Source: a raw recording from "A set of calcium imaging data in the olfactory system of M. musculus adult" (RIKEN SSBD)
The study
In vivo two-photon calcium imaging (Olympus FV1000) at several levels of the adult mouse olfactory system, comparing activity during nasal airflow (natural breathing, artificial sniffing or continuous flow) and during odors at several dilutions.

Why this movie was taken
It is one trial of a concentration series that includes benzaldehyde and valeraldehyde dilutions and blanks. The living mouse is tracheotomized, with artificial sniffing at one cycle per 0.6 s (inferred). GCaMP3 (brighter when calcium rises) reports mitral/tufted cells, inferred to be their dendrites in glomeruli; no structure is labelled. Odor: benzaldehyde 1:100 (inferred from the file label). Stimulus times are not recorded; onset at about 55 s is inferred from sampled trials of the series, and offset is unknown. Both panels show the same 437 x 24 µm strip (0.66 µm per pixel, enlarged 3x). Top: lightly smoothed fluorescence, fixed contrast. Bottom: dF/F against the mean of 48-53 s, 4 µm blur: black no change, red +30%, yellow +80%, white +150% or more, blue -25%, cyan -50%. There are 207 frames, 0.106 s apart, each the mean of 3 scans, covering 48.0-69.9 s of a 73 s recording. Detector offset is not subtracted; motion and bleaching are not corrected.

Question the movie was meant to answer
Does fluorescence along the strip change around the inferred odor time or with the sniff cycle, and if so where, when and in which direction?

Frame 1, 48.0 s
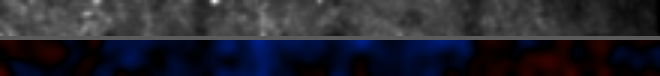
Mitral and tufted cells, the output neurons of the olfactory bulb, probably fill this strip with their dendritic tufts. Inside each glomerulus such tufts receive glutamate from the axons of sensory neurons that share one odorant receptor, while periglomerular and short-axon cells adjust that input by inhibition. In other work mouse glomeruli measure roughly 50-120 µm, so 437 µm could cross several, each tuned differently. GCaMP3 brightens when synaptic drive and spiking let calcium into the dendrites. Because the mouse is tracheotomized, artificial sniffs rather than breathing draw air across the epithelium; airflow alone can drive sensory neurons, mechanically or by carrying background odor. Benzaldehyde, expected near 55 s, will test which dendrites add an odor response to that rhythm, and whether others are suppressed.

The dendrites are now in their pre-odor state. Resting GCaMP3 signal forms a mottled neuropil with a few bright spots and darker gaps, which may be glomerular borders or vessels, and it fades toward one end. Calcium signal sits slightly below the baseline mean through the middle stretch and slightly above it in patches toward both ends. Differences this small could reflect sniff phase, spontaneous activity, noise or slight tissue movement; one frame cannot separate them.

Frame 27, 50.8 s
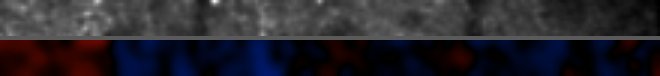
Mitral/tufted dendrites are already following a weak sniff-like rhythm, before any expected odor. Three neighbouring blocks, from just beyond the brighter end to the far dark gap, rise together by roughly 5-15% near 48.7 and 49.4 s. Weaker rises follow near 50.1 and 50.7 s, though not every block joins each one. The spacing is close to the inferred 0.6 s cycle. The largest rise, at 49.4 s, fills about 70 µm of dendrites just past the first gap and is gone by 49.6 s. Dendrites beyond the far gap do the opposite, rising a few percent near 48.5, 49.1, 49.8 and 50.3 s. The brighter end shows little of this rhythm and is only modestly raised at 50.8 s.

The landmarks hold still and neighbouring blocks move in opposite directions, so tissue movement is unlikely to explain this. Glomerulus-sized blocks rising as wholes suggest that each is a glomerulus whose dendrites share input. In other work, external tufted cell bursts, glutamate spillover and gap junctions synchronize such dendrites. Airflow-driven input is the simplest pacemaker; spontaneous bursting could still explain the irregular sizes.

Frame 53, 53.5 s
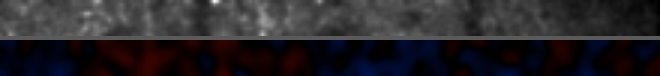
The pre-odor rhythm of the mitral/tufted dendrites is holding its pace, which favors airflow as its driver. The three middle blocks rise together near 51.2, 51.8, 52.4 and 53.0 s, one 0.6 s cycle apart and mostly by 5-10%; the strongest is the block before the first dark gap, at 51.7-51.8 s. Dendrites beyond the far gap rise by about 5% as those blocks dip, clearly at 52.1, 52.7-52.8 and 53.3 s. The brighter end wanders by 5-8% (near 50.9, 51.4 and 52.4-52.9 s) with little relation to the cycle.

The repeated borders again suggest glomerular units, and the two opposed groups probably have different preferred sniff phases. In other work, input latency and inhibition spread such phases across glomeruli. The regularity argues against independent spontaneous bursts, although the period is inferred without an airflow record. The weakly paced end may simply receive little airflow drive; no sustained rise has appeared.

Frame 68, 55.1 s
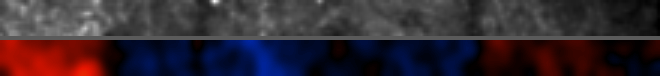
Mitral/tufted dendrites at the brighter end abruptly gain calcium at 55.1 s, the strongest rise so far and close to the inferred odor onset. After a weak rise near 53.8 s they sink 5-9% below baseline by 54.4-55.0 s, then jump to about +20% within roughly a tenth of a second. The rise ends at a border about 70 µm in and the landmarks stay put, so one glomerulus's shared input probably drives it.

Benzaldehyde reaching its receptors is the leading candidate. Earlier bursts in any block stayed near +15% or less, but a single frame cannot exclude an unusually strong airflow-driven or spontaneous burst; persistence over the next sniffs would favor odor.

The middle blocks, raised by up to 8% at 54.8 s, fall below baseline as this end rises. They dipped as far at 53.8 and 54.5 s, so this is their ordinary sniff trough and no new odor-evoked inhibition is needed. Dendrites beyond the far gap rise near 53.8, 54.5 and 55.1 s, still in opposition to the middle. The brighter end, low at 54.4 s, keeps no such strict rhythm.

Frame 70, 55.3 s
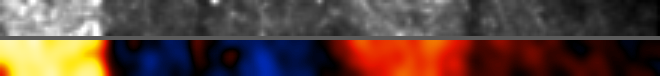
Benzaldehyde is probably now driving two glomeruli, one after the other. At the brighter end, mitral/tufted dendrites climb from about +25% at 55.1 s to roughly +85% at 55.2 s and about +100% at 55.3 s, far beyond any pre-odor rise, so airflow or a spontaneous burst alone is now less likely. Calcium fills this tuft up to the same sharp border, as expected if its dendrites share one receptor's input.

A second block, about 80 µm wide and ending at the far dark gap, starts below baseline, barely rises at 55.2 s, then reaches about +40% at 55.3 s. Its lag of 0.1-0.2 s could reflect lower receptor affinity, slower input or early inhibition. The quiet blocks between the two argue against activity spreading through the tissue.

Those middle dendrites stay roughly 5-10% below baseline, no deeper than before, so lateral inhibition is possible but not shown. Dendrites beyond the far gap remain only weakly raised, as in earlier cycles.

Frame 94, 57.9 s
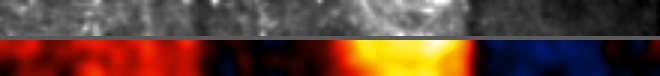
Benzaldehyde probably drives these glomeruli with different time courses, and the sniff rhythm now rides on the response. Mitral/tufted dendrites at the brighter end peak near +125% at 55.7 s, then decline in steps to about +20% by 57.9 s. The block before the far gap builds to about +100% at 56.5-57.1 s and swings on each sniff, falling to +55-65% between peaks. Its persistence across several sniffs strongly favors odor over a spontaneous burst and makes odor offset a poor explanation for the first glomerulus's decline. Receptor adaptation or growing presynaptic inhibition could cause that decline.

The block beside the brighter end starts slightly low, then joins with sniff-paced bursts rather than a plateau: about +24% at 56.2 s, +42% at 56.7 s, +45% at 57.4 s and +26% at 57.9 s. Slower input or release from inhibition could explain its late start. The next stretch stays about 10-13% low until 57.0 s and loses its earlier rhythm, then recovers. Beyond the far gap, dendrites give one burst of about 30% at 55.8 s, then sink slightly below baseline and stop following the sniffs. Odor-evoked lateral inhibition is now more plausible for both, though reduced airflow drive could also lower calcium.

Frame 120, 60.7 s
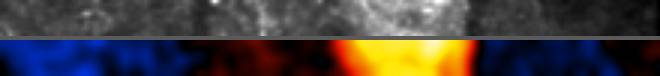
Benzaldehyde's pattern is narrowing to one strongly active glomerulus that is re-excited on every sniff. Mitral/tufted dendrites before the far gap peak near 58.3, 58.8, 59.5, 60.1 and 60.6 s and fall back to about +50-65% in between. The peaks decline gently, from about +90% to just under +80%, so excitatory drive continues with little adaptation.

The first responder at the brighter end instead falls steadily from about +20%, crosses baseline by about 58.9 s and reaches roughly -15% by 60.2-60.7 s, deeper than its pre-odor dips. Its neighbour's continued activity argues against simple odor removal or global bleaching. Receptor adaptation that also removes airflow drive, presynaptic inhibition or mitral/tufted after-inhibition could explain this undershoot.

The adjacent block keeps bursting on each sniff, but ever more weakly, from +20% at 58.5 s to about +6% at 60.3 s, with a final trough slightly below baseline. The next stretch, formerly suppressed, regains small bursts that grow to about +14%, in step with it. Beyond the far gap, dendrites stay 5-8% low without their earlier rises, which strengthens the case for suppression but does not identify its source.

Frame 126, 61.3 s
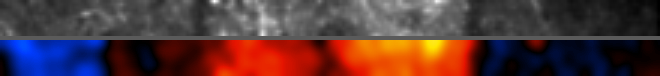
A glomerulus that was suppressed early in the odor response is becoming strongly active while the main benzaldehyde response weakens. Just past the first dark gap, mitral/tufted dendrites follow the sniff with a burst of about +14% at 61.0 s, then jump to nearly +30% at 61.3 s. The rise stops at the usual borders, so shared glomerular input probably drives it. It is already about twice the largest pre-odor burst of this block, so ordinary airflow drive is an unlikely sole cause. Release from suppression, an off-response or slow odor input could each explain it; only the final frame shows the jump.

The strongly driven block before the far gap falls from nearly +80% to about +47% at 61.0 s, rebounds to +61% at 61.2 s, then dips again. The two peaks, about 0.5 s apart, continue its sniff modulation, now on fading drive; odor offset would explain that fading but is not recorded.

The first responder sinks slightly further, to about -17%, while its neighbour returns to baseline, so its undershoot is glomerulus-specific. Dendrites beyond the far gap rise from about 5% low almost to baseline.

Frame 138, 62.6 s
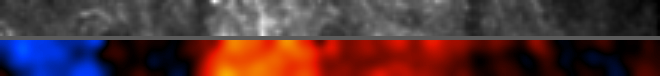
Benzaldehyde's pattern is handing over from one glomerulus to its neighbour. The late-rising mitral/tufted dendrites just past the first dark gap climb from nearly +30% to +46% by 61.5 s, peak near +57% at 62.0 s and still hold about +45% at 62.6 s. That far exceeds the pre-odor bursts and spans about two sniffs, so a single spontaneous burst looks unlikely. Release from inhibition, an off-response or slow odor input could each explain it.

The formerly dominant block before the far gap fades in swings: +57% at 61.6 s, +27% at 62.0 s, +47% at 62.2 s, then about +20%. The 61.6 s peak comes only about 0.4 s after the previous one, and the next returns to 0.6 s spacing, so its timing within the sniff has shifted. A change in odor concentration, such as offset, could alter response latency in this way. It now troughs when the late-rising neighbour peaks, compatible with different sniff phases or mutual inhibition.

Beyond the far gap, dendrites briefly rise at 62.2-62.4 s, most clearly along thin processes (about +25%), hinting that suppression is lifting. The first responder remains about 18% low.

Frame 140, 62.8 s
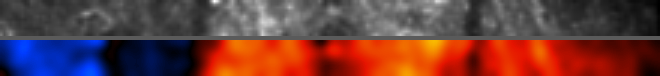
Mitral/tufted dendrites on both sides of the far gap gain calcium together, probably on a shared sniff. The fading benzaldehyde block before the gap rebounds from about +20% to +41% within 0.2 s. Beyond it, dendrites go from near baseline, through a weak rise at 62.7 s, to about +30%, with thin processes near +37%.

These processes also led the rise at 62.2-62.4 s, so the new rise follows about one 0.6 s cycle later. It matches this region's single burst early in the odor response and is several times its pre-odor rises, which strengthens the idea that suppression is lifting. Ordinary airflow drive alone seems too weak; rebound excitation could boost it, and residual or late odor input remains possible.

The late-rising glomerulus stays near +40% and eases slightly instead of stepping up, the first responder stays 18% low, and its neighbour slips slightly below baseline. With landmarks steady, these opposite behaviours argue against a focus shift and for glomerulus-specific drive.

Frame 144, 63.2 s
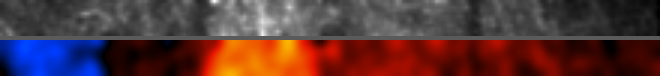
The glomeruli are now alternating within each sniff, which suggests that airflow rhythm is reasserting itself with a different phase in each. Mitral/tufted dendrites on both sides of the far gap lose calcium together: the fading benzaldehyde block drops from about +40% to +16% between 62.8 and 63.2 s, and the dendrites beyond, after reaching +32% at 62.9 s, drop to +12%. Because GCaMP3 itself decays over hundreds of milliseconds, so quick a fall suggests that drive nearly stopped after one sniff-evoked burst.

The late-rising glomerulus does the opposite, dipping to about +32% at 62.9-63.0 s and then climbing to nearly +50%. Before the odor it already rose while the dendrites beyond the far gap fell, so this may be its ordinary sniff timing carried on a sustained drive. Differing input latencies would then be enough, although mutual inhibition could add to the opposition.

The block beside the first responder also turns upward, from about -10% to +5%, again as it did with the late-rising block before the odor. The first responder stays about 20% low, with no visible sniff modulation.

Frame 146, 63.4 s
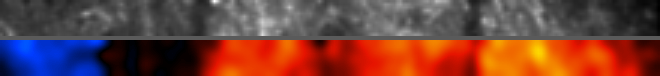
The sniff-paced burst is returning on both sides of the far gap, now strongest beyond it. Mitral/tufted dendrites there climb from +12% at 63.2 s to about +30% at 63.3 s and +50% at 63.4 s, their largest rise so far, with one thin process near +60%. The previous burst peaked at 62.8-62.9 s, so the 0.6 s spacing strengthens sniff locking. Leftover calcium explains only part of the growth, because the step itself is larger than the last one. Rebound excitation or fading inhibition probably boosts it; late or residual odor input remains possible.

The former benzaldehyde block starts rising in the same frame but reaches only about +36%, as if its odor drive has waned to sniff-sized bursts.

The late-rising glomerulus again moves oppositely, from nearly +50% to +35%. Its repeated dip with each burst supports cycle-by-cycle opposition. A different input latency could cause it, as could inhibition from its active neighbours. The first responder stays about 18% low, apparently outside this rhythm.

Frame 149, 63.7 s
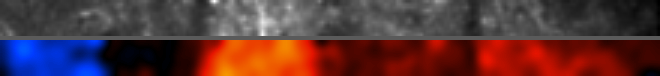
The sniff-paced burst on both sides of the far gap is ending, and drive is passing back to the late-rising glomerulus. In the former benzaldehyde block, mitral/tufted dendrites are already losing calcium at 63.5 s and fall from about +36% to +12% by 63.7 s. Dendrites beyond the gap nearly hold their level for one more frame, then drop from about +46% to +21%, with the thin process fading alongside. So brief an episode fits a single sniff-evoked volley better than a sustained odor input.

The late-rising glomerulus bottoms near +30% at 63.5 s, then climbs to about +44% by 63.7 s. This second alternation, roughly 0.5-0.6 s after the last, supports opposite phases within each sniff. The climb needs fresh calcium entry, so later sensory input or release from neighbours' inhibition could each drive it.

The first responder stays about 20% low and outside this rhythm. Its neighbour stays near baseline, with only a faint dip and recovery alongside the late-rising block.

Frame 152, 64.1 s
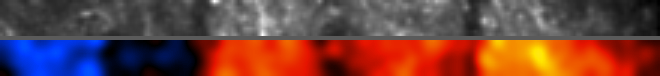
A third volley now reaches mitral/tufted dendrites on both sides of the far gap, about 0.6 s after the last, which makes sniff locking the best explanation for these bursts. Beyond the gap, calcium first ebbs to about +16% at 63.8 s, then jumps to +43% at 63.9 s and +54% by 64.1 s, with the thin process near +70%. The former benzaldehyde block rises in the same frame, from +12% to +30%, a little short of its last peak. Beyond the gap these volleys are several times larger than the pre-odor rises, so airflow alone is not enough; residual odor or rebound excitation must add to it. In the former benzaldehyde block the bursts also come about a quarter of a second later in the sniff than its pre-odor rises did, which favors dwindling odor.

The late-rising glomerulus peaks near +52% while the others are low, then falls to about +37% as they fire, a third alternation. GCaMP3 decay after an earlier volley could explain that fall without inhibition.

The first responder stays about 20% low. Its neighbour slips just below baseline, as near 62.8 s, so it may weakly follow the opposite phase.

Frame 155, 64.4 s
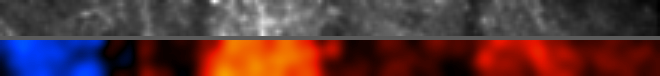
Mitral/tufted dendrites on both sides of the far gap are coming off their third volley, with the sniff-paced cycle steady beyond the gap but running down before it. Dendrites beyond the gap fall from about +54% at 64.1 s to +19% by 64.4 s, close to their level one sniff earlier at 63.7 s, so their input is probably similar from sniff to sniff. The former benzaldehyde block falls from +30% to about +7%; its last three peaks have shrunk from about +41% to +36% and +30%, as expected of fading residual odor, although adaptation is also possible.

The late-rising glomerulus again does the opposite, climbing from about +37% to +47%. GCaMP3 decay cannot produce that rise, so its dendrites must gain fresh calcium, from later-arriving sensory input or release from inhibition. Its sustained elevation is fading far less than the main odor response.

The first responder's neighbour rises from slightly below baseline to about +4% at 64.4 s, in step with the late-rising block, modestly supporting the opposite phase suggested earlier. The first responder stays about 20% low.

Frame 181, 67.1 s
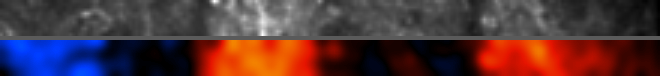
Mitral/tufted dendrites on the two sides of the far gap are parting ways in strength but not in timing. Beyond the gap they burst on every sniff, near 64.6, 65.2, 65.8, 66.4 and 67.0 s. These peaks hold at about +55% until 65.2 s, then ease to +46%, +43% and +36%, with ebbs to about +15-25% between them. The former block rises in the same sniffs, but only to +20%, +15%, +12%, +9% and finally +4%, and its troughs reach slightly below baseline. Its fading volleys fit dwindling residual odor; adaptation or after-inhibition could contribute. The slower decline beyond the gap suggests a different sensitivity to whatever drives both.

The late-rising glomerulus keeps its opposition, with highs of about +40-50% near 65.0, 65.6, 66.3 and 66.8 s and lows of about +30-40% as the others fire. That regular exchange fits fixed sniff phases, with or without mutual inhibition. The neighbour of the first responder follows it weakly, then gives a clearer rise of about 15% at 66.8 s. The first responder remains about 20% low, its suppression outlasting many sniffs.

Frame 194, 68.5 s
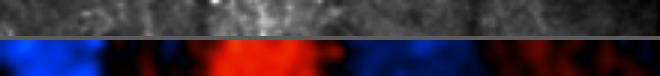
Sniff-paced drive is weakening beyond the far gap, while the first responder's neighbour bursts more strongly in the opposite phase. Beyond the gap, mitral/tufted dendrites still pulse about every 0.6 s, but their highs shrink from about +36% at 67.0 s to +25% at 67.6 s and +20% at 68.2 s, and they fall to about +4% by 68.5 s. Such a run-down argues against a steady airflow response; fading residual odor or rebound excitation, or growing adaptation, would fit better.

The former benzaldehyde block loses its bursts and sinks to about -8%, perhaps the start of an after-response undershoot like the first responder's. The late-rising glomerulus steps down while still swinging with the sniff, from highs near +43% at 67.2-67.3 s to about +35% at 68.0 s, with lows near +25-30%, so its sustained drive is easing too.

The first responder's neighbour rises to about +14% at 67.4 and 68.0 s, when dendrites beyond the gap are low. With its rise at 66.8 s, this strengthens the suggested opposite sniff phase and argues against bleaching alone. The first responder stays about 20% low.

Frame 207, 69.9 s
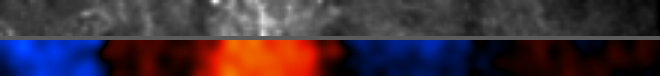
The late-rising glomerulus keeps its sustained drive while the sniff-paced bursts beyond the far gap almost die out. Its mitral/tufted dendrites swing with the sniff, reaching about +37% at 68.6 s, +36% at 69.3 s and nearly +40% at 69.9 s, with lows of about +23% at 68.8 s and +29% at 69.5 s. These are cycle-by-cycle swings around a plateau slightly above +30%, not a loss and recovery of drive. Persistent release from inhibition or an off-response could sustain the plateau, with odor offset still unrecorded.

Beyond the far gap, calcium rises to about +13% at 68.7 s but only +6% at 69.5 s, ending near baseline. Drive here is probably back to its weak pre-odor size.

The first responder's neighbour dips just below baseline at 68.9 s and rises about 11% at 69.4 s, mostly opposite to those dendrites, though both rise near 68.7 s. The former benzaldehyde block stays 8-10% low and the first responder 17-20% low. Such lasting undershoots suggest adaptation or prolonged inhibition. Bleaching alone is unlikely, because both blocks lie beside dendrites at or above baseline.

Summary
Mitral/tufted dendrites share sensory input within each glomerulus, while local inhibition shapes their output; GCaMP3 reports the resulting calcium. Before about 55 s, four glomerulus-sized blocks already followed a 0.6 s rhythm by a few percent, rarely up to about 15%. The three middle blocks rose together and the dendrites beyond the far gap rose between them, probably driven by airflow; the end block was barely paced. At 55.1-55.3 s the end block jumped to about +100%, and the block before the far gap followed 0.1-0.2 s later, as expected if benzaldehyde drives two glomeruli. The first peaked near +125% at 55.7 s, crossed baseline by about 58.9 s and stayed 15-20% low to the end. The second peaked near +100% at 56.5-57.1 s, pulsed on every sniff, faded after 61 s and ended about 8% low. The block beside the first gave sniff-paced bursts up to +45%. A middle block, suppressed by 10-13% early in the response, rose at 61.3 s to nearly +60% and remained near +40% at 69.9 s. Beyond the far gap, one burst at 55.8 s gave way to weak suppression, then to bursts of up to +55% every 0.6 s from 62.2 s, which faded by 69.5 s.

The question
Yes: mitral/tufted calcium changes near the inferred onset and with the sniff cycle, in both directions. The end block and the block before the far gap rise at 55.1-55.3 s while the middle stays slightly low. A blank trial of the same strip lacks these large rises: its end block reaches only about +25% and the block before the far gap stays within its sniff swings, so odor is well supported. The blank also shifts slightly near 55 and 61 s, which suggests that switching the flow alone matters a little and that delivery ended near 61 s. Sniff-period modulation is present before odor (about 3-5% amplitude in four blocks), during it in the strongly driven block, and afterwards beyond the far gap and in the late block. Without an airflow trace, true inhalation phase is unknown. Bleaching is minor: the blank shows at most a few percent decline.

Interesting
1. The late glomerulus rises about six seconds after the first and stays high. The same rise appears near 61 s at 1:300 and 1:900 benzaldehyde but not with valeraldehyde 1:300 or the blank. Its timing favors a benzaldehyde-specific off-response or release from inhibition; slow odor input is less likely, although a weak climb begins before 61 s at the weaker dilutions. Varying odor duration while recording odor at the nose and imaging sensory axons would separate these.

2. The first responder peaks equally at all three dilutions, suggesting a saturated response, then falls below baseline while another glomerulus remains strongly active. At 1:100 it stays silent to the end; at 1:900 sniff-paced activity returns by about 62 s. Dose-dependent receptor adaptation or lasting inhibition could explain this. In other work, 30 s of odor reduced later glomerular responses mainly at the periphery [PMC4585128]. Axon imaging and local GABA-receptor block would test it.

3. Beyond the far gap, weaker odor produces more activity during the odor: sustained sniff bursts at 1:900, declining ones at 1:300, but one burst and then suppression at 1:100. The bursts after 62 s could therefore mean that residual benzaldehyde is falling back into an effective range, or that rebound excitation follows inhibition. Single trials limit confidence. Stepping the concentration down slowly and measuring clearance would test this.

4. The late glomerulus dips as dendrites beyond the far gap burst, before the odor and again from 62 s almost to the end. Its position in the 0.6 s cycle hardly changes, so differing input latencies may suffice and mutual inhibition is not required. By contrast, the block before the far gap shifts about a quarter of a second later in the cycle after 61 s, perhaps because weaker odor acts with longer latency. Changing sniff rate with an airflow record, then silencing periglomerular or short-axon cells, would help distinguish these.

